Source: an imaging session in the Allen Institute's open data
# Turned down by strong patterns: interneurons in the upper layers of mouse visual cortex

Inhibition is often pictured as following sensory drive: the stronger the stimulus, the harder the inhibitory cells work. In this patch of primary visual cortex, most did the opposite. Of 441 interneurons, 414 were less active during strong moving stripes than during faint ones. When the stripes ended and the screen stayed grey, the population rose to about the level it reached with faint stripes. It held that plateau for six minutes, dipping when the mouse stopped running.

Only 18 cells preferred strong stripes. Fourteen of them behaved as a team, even with nothing on the screen, and they look like the obvious source of the suppression. Yet the suppression was deepest when they were not responding, and their spontaneous bursts did not reproduce it. Something broader seems to turn this inhibitory network down.

## The circuit and the experiment

Other work divides cortical interneurons into a few families. Parvalbumin (PV) cells inhibit the bodies of excitatory neurons, and somatostatin (SST) cells inhibit their dendrites. VIP cells inhibit SST cells and are inhibited in return. Layer 1, just under the surface, holds neurogliaform and related cells, which sit among long-range inputs from other brain areas.

Here one male mouse, six and a half months old, carried the calcium indicator jGCaMP8s under a driver common to all these families. Eight planes, each 400 µm square and from 19 to 294 µm deep, were imaged about 11 times a second. The two planes above 100 µm are treated as layer 1 and the rest as mostly layer 2/3. Noisy cells and likely duplicates are not counted. No cell's family is known, so every such label below is a guess.

The mouse belonged to a learning study, but in this session it only watched, free to run on a disc. It saw 1,092 drifting gratings, assumed to be large, in eight directions, each lasting two seconds with a one-second grey gap. Two blocks varied contrast from 5 to 80% at a drift rate of one cycle per second (1 Hz). Two varied drift rate from 1 to 15 Hz at 80% contrast. Six minutes of grey screen divided the hour. The logged stimulus times ran 20 seconds early and were realigned, and the order of the stimulus labels was inferred from the responses.

Activity is given as ΔF/F, the fractional rise of a cell's fluorescence above its baseline. "Faint" means 5–10% contrast and "strong" means 40–80%. Activity levels for gratings and grey are compared during running unless stated otherwise.

## 1. Strong gratings turn down nearly the whole population

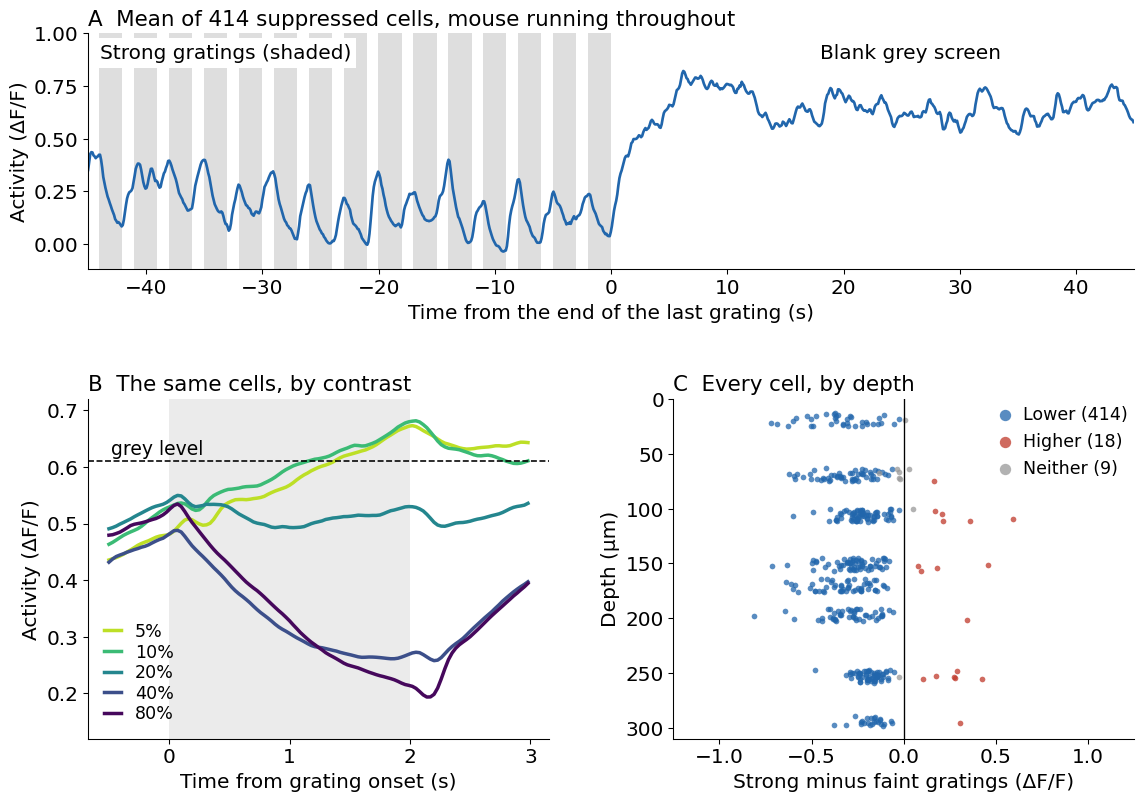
Strong gratings lowered 94% of the cells relative to faint ones, with 89 to 100% in every plane (panel C). Mean activity across all cells was 0.58 on the grey screen and about 0.60 during faint gratings. It fell to 0.50 at 20% contrast, 0.28 at 40% and 0.27 at 80%. Most of the change therefore came within one doubling of contrast. At 80%, 346 cells (78%) were significantly below their own grey level, and spiking estimated from the calcium signal was roughly 30% of its grey value.

The fall began within about 0.15 seconds and was half complete by 0.8 seconds, a pace partly set by the indicator (panel B). One second of grey was too short for recovery, so a train of strong gratings held the cells down in a sawtooth until it ended (panel A).

The cells still carried information about the stimulus. On held-out trials, the suppressed cells identified which of eight directions a strong grating had moved 69% of the time, against 12.5% by chance. One direction also escaped suppression at 20% contrast in both contrast blocks, raising activity by 0.10 while the others lowered it by 0.07.

Running does not explain the suppression: speed was similar at every contrast, and 389 cells showed the effect while the mouse stood still. At rest the cells were less active and most of the fall came earlier, from 0.26 during faint gratings to 0.13 at 20% and 0.08 at 80%. Nor is the cause the glow of surrounding fibres, the neuropil. The effect was present with or without that glow subtracted, and in 82 of the 83 cells that stood out most brightly from it. All 389 cells suppressed in the first contrast block kept that sign in the second, and shuffled contrasts typically yielded none.

Suppression by contrast is known in VIP cells, which prefer faint gratings and one direction of motion (Millman et al., 2020, eLife). Layer 1 neurogliaform cells are also reported to prefer faint gratings (Huang et al., 2024, preprint), which fits the 92 of 100 layer 1 cells suppressed here. The extent of the effect in deeper planes is the surprise. With half-second gratings up to 60° across, Bugeon et al. (2022, Nature) found most interneuron families predominantly excited, and only the Sncg family uniformly suppressed. The present sample may under-represent PV and SST cells.

## 2. The likeliest suppressors stop responding when suppression is deepest

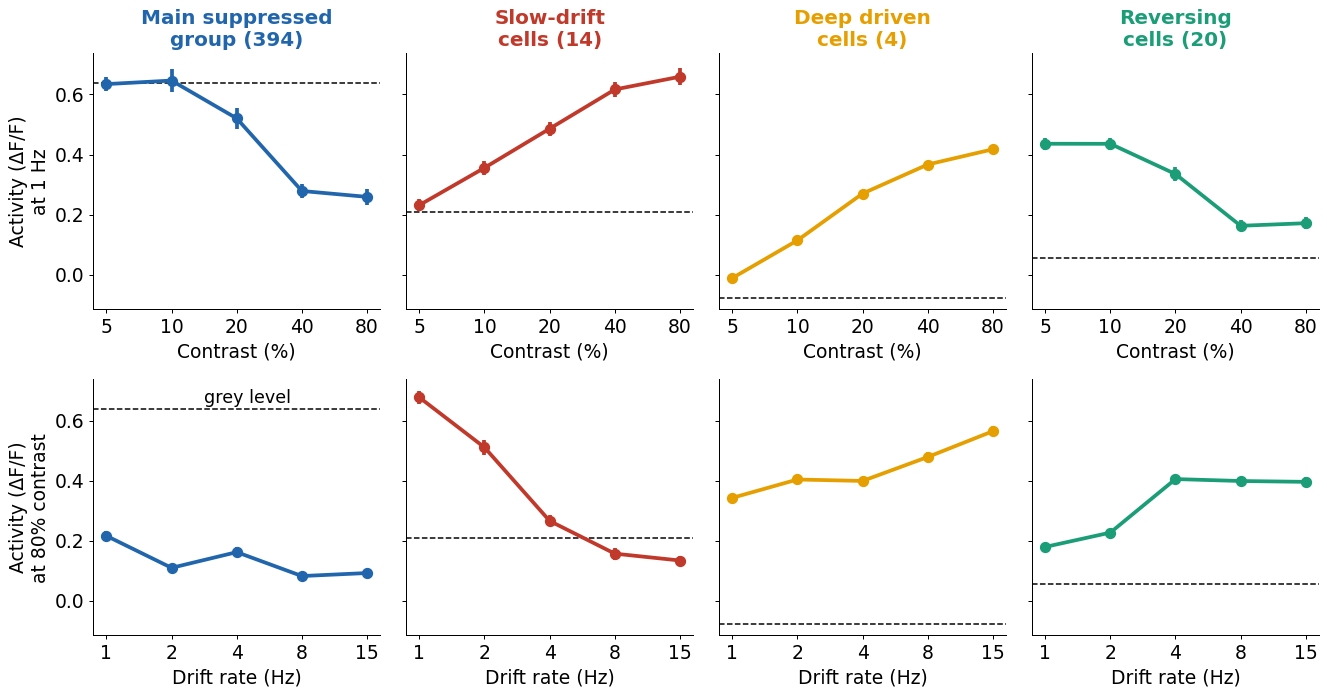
Dashed lines in the figure mark each group's activity on the grey screen. The 18 cells that preferred strong gratings fell into two sets.

Fourteen were **slow-drift cells**, nine of them at 106–151 µm. Their activity climbed with contrast from 0.21 on grey to 0.66. As a group they responded twice as much to the stripes inferred to be horizontal and vertical as to oblique ones (rises of 0.59 and 0.30). Their activity fell steeply with drift rate, from 0.68 at 1 Hz to 0.27 at 4 Hz and 0.13 at 15 Hz. Their liking for high contrast resembles that reported for SST cells (Millman et al., 2020).

The contrast series alone suggests a simple seesaw in which these cells rise and push the others down. Consistent with that, trials on which they responded more than usual had slightly lower activity in the 394 cells of the main suppressed group (correlation −0.23).

Fast gratings break the seesaw. At 8–15 Hz the slow-drift cells gave no response, yet the main group sank to 0.09, below the 0.22 it reached at 1 Hz. The two groups moved oppositely across the contrast series (correlation −0.58) but together across the drift series (0.45), leaving no overall relation (0.06). These 14 cells cannot be the general cause of the suppression.

Four **deep driven cells**, all at 253 µm, responded to all directions and drift rates, which would suit PV cells close to the thalamic input. Their tuning appears to mirror that of the main group (correlation −0.89), but this is poor evidence that they suppress it. They were only 10–15% brighter than their neuropil, which itself dimmed during strong gratings, so subtracting it could alone produce the mirror. Without the subtraction they still responded to gratings, but the mirror relation vanished (0.11), as did their preference for high contrast.

Two mechanisms remain plausible. Inhibitory cells that were not sampled, perhaps deeper ones, could suppress the upper layers. Alternatively, a large, strong grating could withdraw the local excitation that keeps the interneurons active. In networks stabilised by inhibition, excitation and inhibition can fall together as a stimulus grows (modelled by Obeid and Miller, 2025, eNeuro). Excitatory cells were not recorded, so this session cannot decide between the two.

## 3. Some cells want gratings either faint or fast

Twenty of the suppressed cells had an odd combination of preferences (right column of the figure above). These **reversing cells** were nearly quiet on grey, at 0.06. Faint, slow gratings raised them to 0.44, but strong, slow gratings only to 0.17. When the same strong gratings drifted at 4–15 Hz, they rose again to 0.40. Of 18 such cells picked from half the trials, 16 preferred fast to slow drift in the other half. Eighteen of the twenty lay at 170–253 µm. They appear to be one end of a continuum, since 136 cells (31%) exceeded their grey level by more than 0.1 during faint gratings, including about half of those at 170–197 µm.

Reversing cells were thus active when a grating was present and the slow-drift cells were not strongly engaged. The two tuning profiles correlated at −0.74, partly because of how the groups are defined. A reasonable guess is that reversing cells receive broad visual excitation, from which slow-drift cells remove the strong, slow part. The evidence for a direct connection is weak, however: their trial-to-trial fluctuations correlated at only −0.10.

## 4. The slow-drift cells burst together with no stimulus

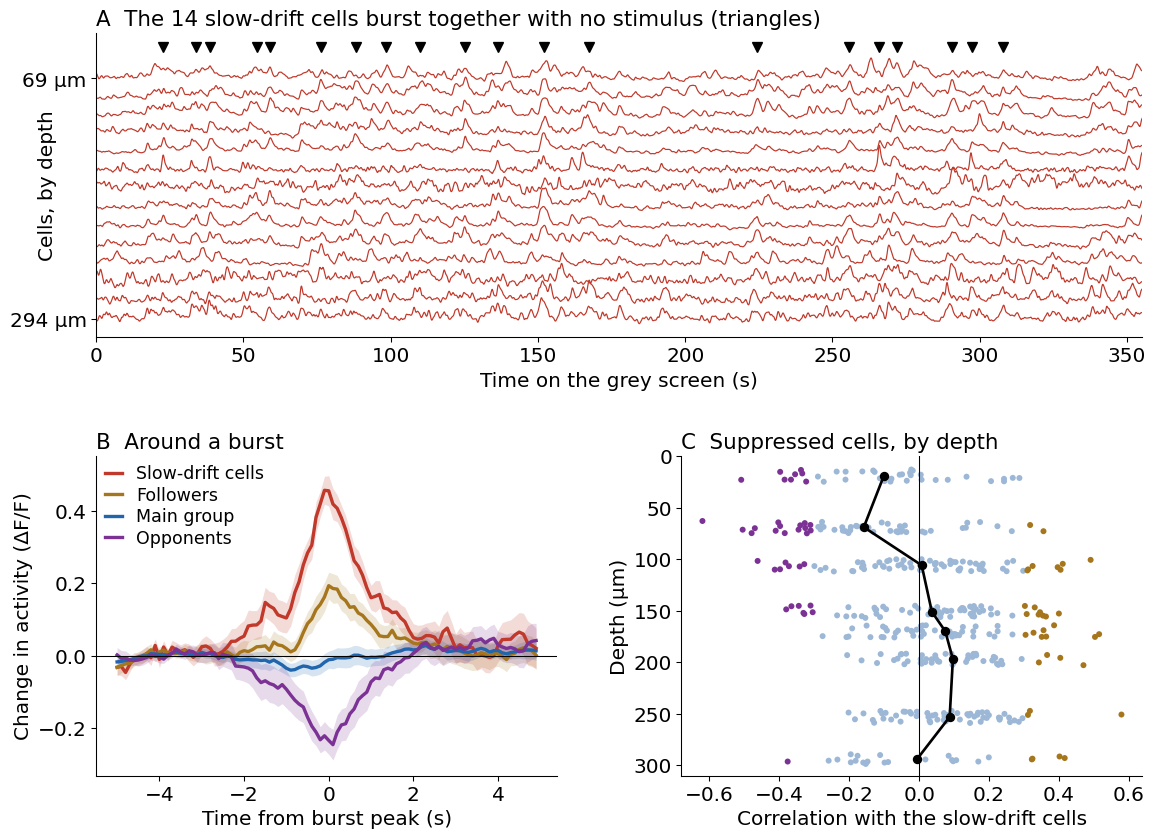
The slow-drift cells were grouped by their responses to gratings alone, yet they also acted together on the grey screen (panel A). They produced 20 joint bursts in six minutes, against fewer than one on average when their traces were shifted in time. A typical burst lasted under three seconds and peaked at 0.59, close to their activity during a strong, slow grating.

With running accounted for, pairs of these cells correlated at 0.37, four times the 0.09 of pairs in the main group. None of 2,000 random sets from the same depths exceeded 0.25. The correlation remained 0.35 after removing each cell's local neuropil, and was 0.29 for pairs in different planes and more than 150 µm apart.

The bursts provide a second test of the seesaw. A strong grating held the main group 0.38 below its grey level, but a burst changed it by only −0.02 ± 0.02 (panel B). That flat average concealed two opposed sets. Thirty-eight suppressed cells were clear opponents of the slow-drift cells, with correlations below −0.3, and 36 were clear followers, above 0.3. Chance produced almost none. Opponents picked in one half of the grey period fell by 0.21 during bursts in the other half, while followers rose by 0.15.

The sign depended on depth (panel C). Layer 1 held 23 of the 38 opponents but only 2 of the 36 followers. During a burst the suppressed cells of layer 1 fell by 0.11 on average, while rises and falls among the deeper ones cancelled (0.01 ± 0.02).

This would fit SST cells of the Martinotti type, whose axons climb into layer 1. Shared excitation could recruit them along with the followers, while their axons inhibit the opponents. That wiring is a hypothesis, and the influence could run the other way, with pauses in the opponents releasing the bursts. Unrecorded eye movements could also have triggered them.

## 5. Neighbours are slightly more alike, in both fluctuations and tuning

Over the whole hour, a single pattern accounted for 37% of the variance in activity, and 95% of cells moved with it in the same direction. Beneath this common swing lay finer structure. On the grey screen, main-group cells in the same plane correlated at 0.19 when 15–50 µm apart and at 0.07 when more than 300 µm apart. Pairs in different planes showed the same trend, from 0.12 to 0.05.

Similarity of stimulus tuning was high at all those distances within a plane, from 0.70 to 0.66, because the cells shared the same suppression. With the population's common signal set aside, tuning was about as local as the fluctuations. Its similarity fell from 0.13 to 0.02 with distance, and grey-screen correlations from 0.11 to about zero.

Pairs that fluctuated together on grey also tended to do so across repeats of a grating (correlation across pairs, 0.46). The same local inputs may operate with and without a stimulus, on top of a suppression that reaches the whole field. These small correlations need caution, because removing all signal shared with the local neuropil cut their average by more than half.

## 6. A quarter of layer 1 cells go quiet through a long spell of running

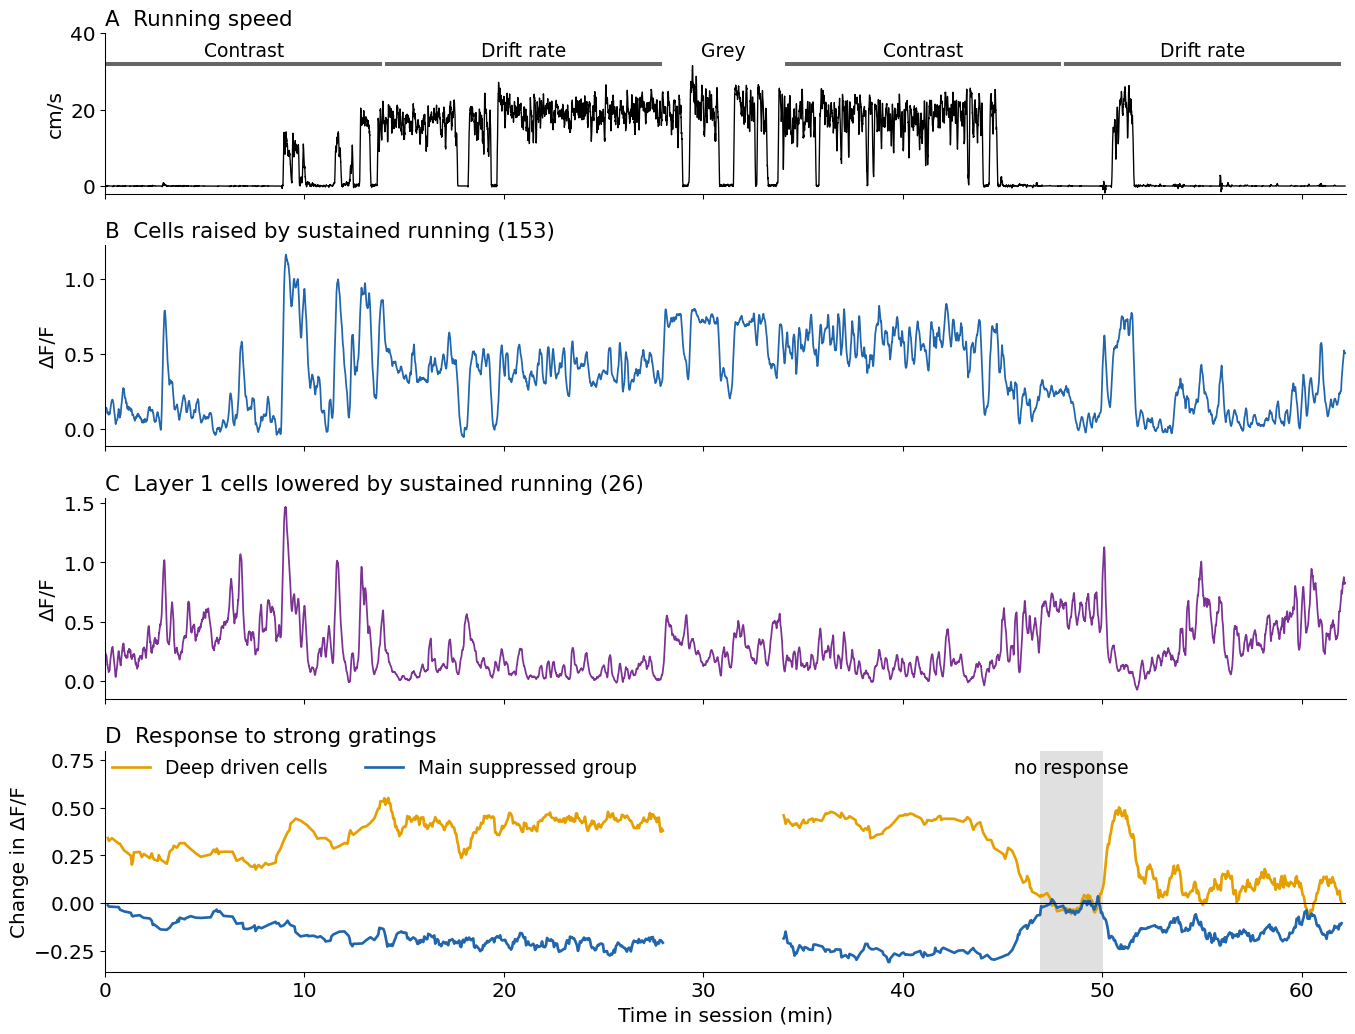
The mouse sat still for nine minutes, made a few short runs, and then ran at nearly 20 cm/s for half an hour with only brief pauses (panel A). Its first run raised activity in 95% of cells. The rise averaged 0.89 in layer 1 and about half that below 250 µm. Excitation of interneurons by locomotion is well established (Pakan et al., 2016, eLife).

Sustained running, meaning more than 40 seconds into a bout, separated the layers. With contrast and drift rate matched, 40% of the 341 deeper cells were consistently more active than at rest and only 4% less so. In layer 1, 17% were more active and 26% less. The raised cells followed each bout, staying up while it lasted and falling in the pauses (panel B).

The 26 lowered layer 1 cells averaged 0.40 during the opening rest and surged to 1.26 in the first run. They then sank to 0.09–0.14 while the mouse ran steadily through the gratings, and returned to 0.41 in the final rest (panel C). That recovery argues against steady drift of the recording.

Their tie to running itself was loose, however. They stayed low through most brief pauses, and on the grey screen they sat near 0.3 whether the mouse ran or not. They had already fallen before a one-minute run late in the session, and remained low for two minutes after it. They also surged to about 1 at minutes 3, 7 and 50, when the mouse barely moved, whereas the later runs began with little or no surge.

Abrupt steps in fluorescence suggest that the tissue shifted slightly early in some runs, so the size of the onset surges is uncertain. The layer difference in sustained running held among the cells least affected, with 31% lowered in layer 1 and 3% below.

These layer 1 cells thus seem to follow a state that lasts minutes, rather than each bout of movement. One guess is that they signal sudden arousal, and are held down by other interneurons once the mouse has settled into an active state. Pupil size was not available to test this, and the session held only one long active spell.

## 7. For three minutes, the gratings had no measurable effect

From minute 47 to minute 50, with the mouse at rest, visual responses vanished (panel D above). Across 49 strong gratings, the main group changed by −0.01 ± 0.01 from the preceding gap, compared with −0.21 during running and −0.14 during later rest. No single cell responded significantly, and the driven cells lost their responses too. The network was still active: the main group sat at 0.26 during these gratings, about twice its level during gratings in later rest. The episode ended with a jerk of the running disc, and responses were back to full size in the run that followed.

A closed or obscured eye is the simplest explanation. A drowsy state or a display fault are others, and none could be checked. If the display kept running as logged, the episode also shows that the suppression is not an optical effect of the screen on the microscope.

Ordinary rest weakened the responses unevenly. In the final ten minutes the response of the deep driven cells shrank to a fifth of its running size, 0.09 against 0.43, while suppression of the main group kept two-thirds of its size. In the opening rest the order was reversed: the deep cells kept more than half and the suppression about two-fifths. This is a further reason to doubt that these four cells set the depth of the suppression.

## What this suggests about the circuit

While this one mouse ran, the upper layers maintained high inhibitory activity when the visual scene was blank or faint, and more than half of it was withdrawn above about 20% contrast. Within that common response, a small ensemble signalled strong, slow patterns, and a deeper set of cells favoured faint or fast ones. Part of layer 1 surged in the first runs but was quiet through the long active spell that followed.

Less interneuron activity need not mean less inhibition of excitatory cells, because many interneurons inhibit one another. One possible reading is that the active majority sets the cortex up for weak signals, and that strong patterns hand control to a few driven cells and to deeper circuits. Identifying these cells by gene expression, and recording their excitatory neighbours, would test that reading.

